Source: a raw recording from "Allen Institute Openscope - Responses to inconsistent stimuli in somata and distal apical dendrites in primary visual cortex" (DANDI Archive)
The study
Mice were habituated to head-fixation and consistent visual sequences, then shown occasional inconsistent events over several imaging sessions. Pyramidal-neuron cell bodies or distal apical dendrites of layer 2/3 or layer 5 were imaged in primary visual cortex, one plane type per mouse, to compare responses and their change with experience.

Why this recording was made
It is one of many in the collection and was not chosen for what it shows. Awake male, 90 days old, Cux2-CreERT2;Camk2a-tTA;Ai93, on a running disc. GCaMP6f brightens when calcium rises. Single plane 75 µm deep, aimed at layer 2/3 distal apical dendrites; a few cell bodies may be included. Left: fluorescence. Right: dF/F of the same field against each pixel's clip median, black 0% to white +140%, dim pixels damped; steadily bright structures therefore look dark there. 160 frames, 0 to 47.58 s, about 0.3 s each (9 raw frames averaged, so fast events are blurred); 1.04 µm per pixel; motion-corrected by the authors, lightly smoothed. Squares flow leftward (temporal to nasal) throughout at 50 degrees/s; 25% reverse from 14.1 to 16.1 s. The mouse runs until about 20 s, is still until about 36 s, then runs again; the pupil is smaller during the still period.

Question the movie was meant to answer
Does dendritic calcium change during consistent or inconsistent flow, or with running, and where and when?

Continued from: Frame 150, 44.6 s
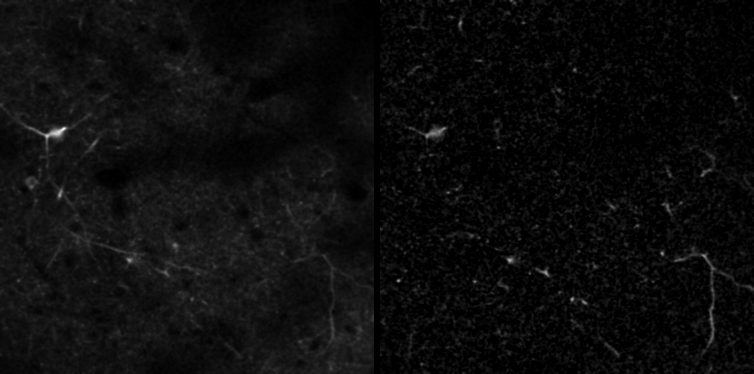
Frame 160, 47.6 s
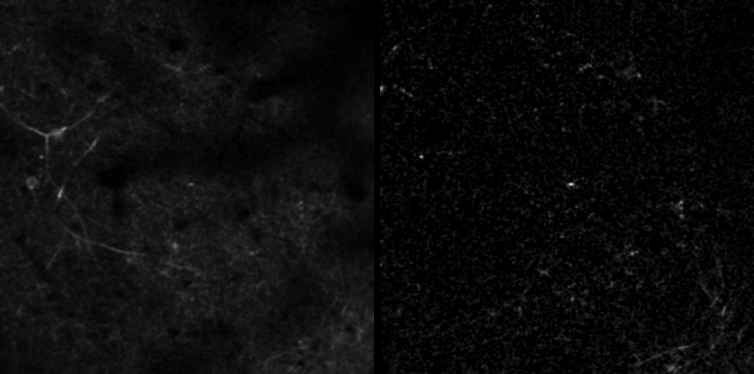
The forked dendrites take over as the large arbor falls quiet, then field activity collapses again. They rise by 45.2 s with their separate short segments, the same set that fired when running resumed. All strengthen by 45.5 s, are nearly gone by 46.1 s and return weakly at 46.4 s. This repeated shared timing strengthens the case for one tuft crossing the plane in pieces, though synchronised neighbours remain possible. The distant forked dendrite fades gradually until 45.5 s, its long branch outlasting its finer pieces.

Isolated spots then flash at 47.0 and 47.6 s, perhaps local inputs or steeply crossing dendrites, and fine processes appear faintly in the far corner by the end, where a peripheral group was also active at 17.4 s. The arbor stays quiet while running and consistent flow continue, so neither is sufficient to keep it firing.

Across the clip, calcium events were brief and cell-specific. The single reversal brought one weak arbor event, matched by another just before it, and no obvious field-wide response. The forked dendrites and compact node fired mostly while the mouse ran and the curved dendrite mostly while it was still, which hints at cell-specific modulation by state, but one still period cannot establish it.

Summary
Layer 2/3 pyramidal neurons extend apical tufts toward the cortical surface. In other work, feedback reaches these tufts, and calcium enters them during local dendritic spikes or back-propagating action potentials. Here, calcium events were brief and cell-specific, passing among sparse neurons with near-silent intervals between. One large arbor discharged strongly at 5.7 s while the mouse ran, at 22.7 and 27.5 to 28.1 s while it was still, and at 40.1, 41.3 and 44.0 s after running resumed; it fired weakly at 13.2 and 14.7 s. Each time its branches rose together, usually within one or two 0.3 s samples, as expected from spikes invading the tuft, perhaps boosted by dendritic spikes. Most bursts cleared within about 0.6 s. Thin branches usually emptied first, while the thick body, probably a superficial soma or apical trunk, often lagged, consistent with its larger volume relative to membrane. Three other recurrent groups fired largely on their own schedule: a set of forked dendrites, a compact node with radiating dendrites, and a long curved dendrite.

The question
The movie answers this partly. Dendritic calcium clearly changes during consistent flow, in different cells at different times, whether the mouse runs (0.0, 5.7, 10.8 s) or is still (22.7, 28.1, 32.9 s). Neither running nor a flow change is therefore needed for a tuft-wide event. During the single reversal (14.1 to 16.1 s) the arbor fired weakly at 14.7 s, about half a second after onset, but an equal event at 13.2 s preceded it. The active share of the field did not rise, nor did it rise at the reversals in three other clips of this dataset. One trial cannot exclude weak or cell-specific responses.

Running appears to matter for some cells. The compact node was silent through the still period and active in both runs, and the forked dendrites were nearly so, whereas the curved dendrite fired mostly at rest. Diffuse fluorescence was about 5% higher during running, tracking pupil size too. In layer 5 of visual cortex, running is known to raise mean tuft calcium (PMC6974354). With one stop and one restart, and with the node already quiet for the last 10 s of the first run, this movie cannot establish the effect.

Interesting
First, the large arbor's events involved nearly all its visible branches (28.1 s), suggesting that its tuft often works as one unit, as in layer 5 tufts, where only about 3% of events were branch-specific (PMC6974354). At 44.0 s, however, the long branch rose far less than the branches near the body, as if spikes attenuated outward. I am confident of the shared rise but not its cause; averaging hides direction, and small branch events could be missed. Fast simultaneous imaging of soma and tuft, with local NMDA-receptor or calcium-channel block, would test this.

Second, neurons seem to prefer different states: the forked dendrites (36.2 s) and compact node (38.0 s) running, the curved dendrite (32.9 s) rest. The arbor and node were active together at 40.1, 41.6 and 44.0 s yet alone at other times, so they may share some input. Confidence is low. Session-long correlations with speed and pupil against shuffled events, with reconstruction of each cell, would test it.

Third, a bead on the arbor's longest branch brightened far more than its shaft during the two weak events (13.2, 14.7 s), and compact spots flashed alone (40.7, 47.6 s). They could be spines receiving input or dendrites crossing the plane steeply; I cannot choose between them. Fast volumetric imaging with glutamate and calcium sensors would separate these.

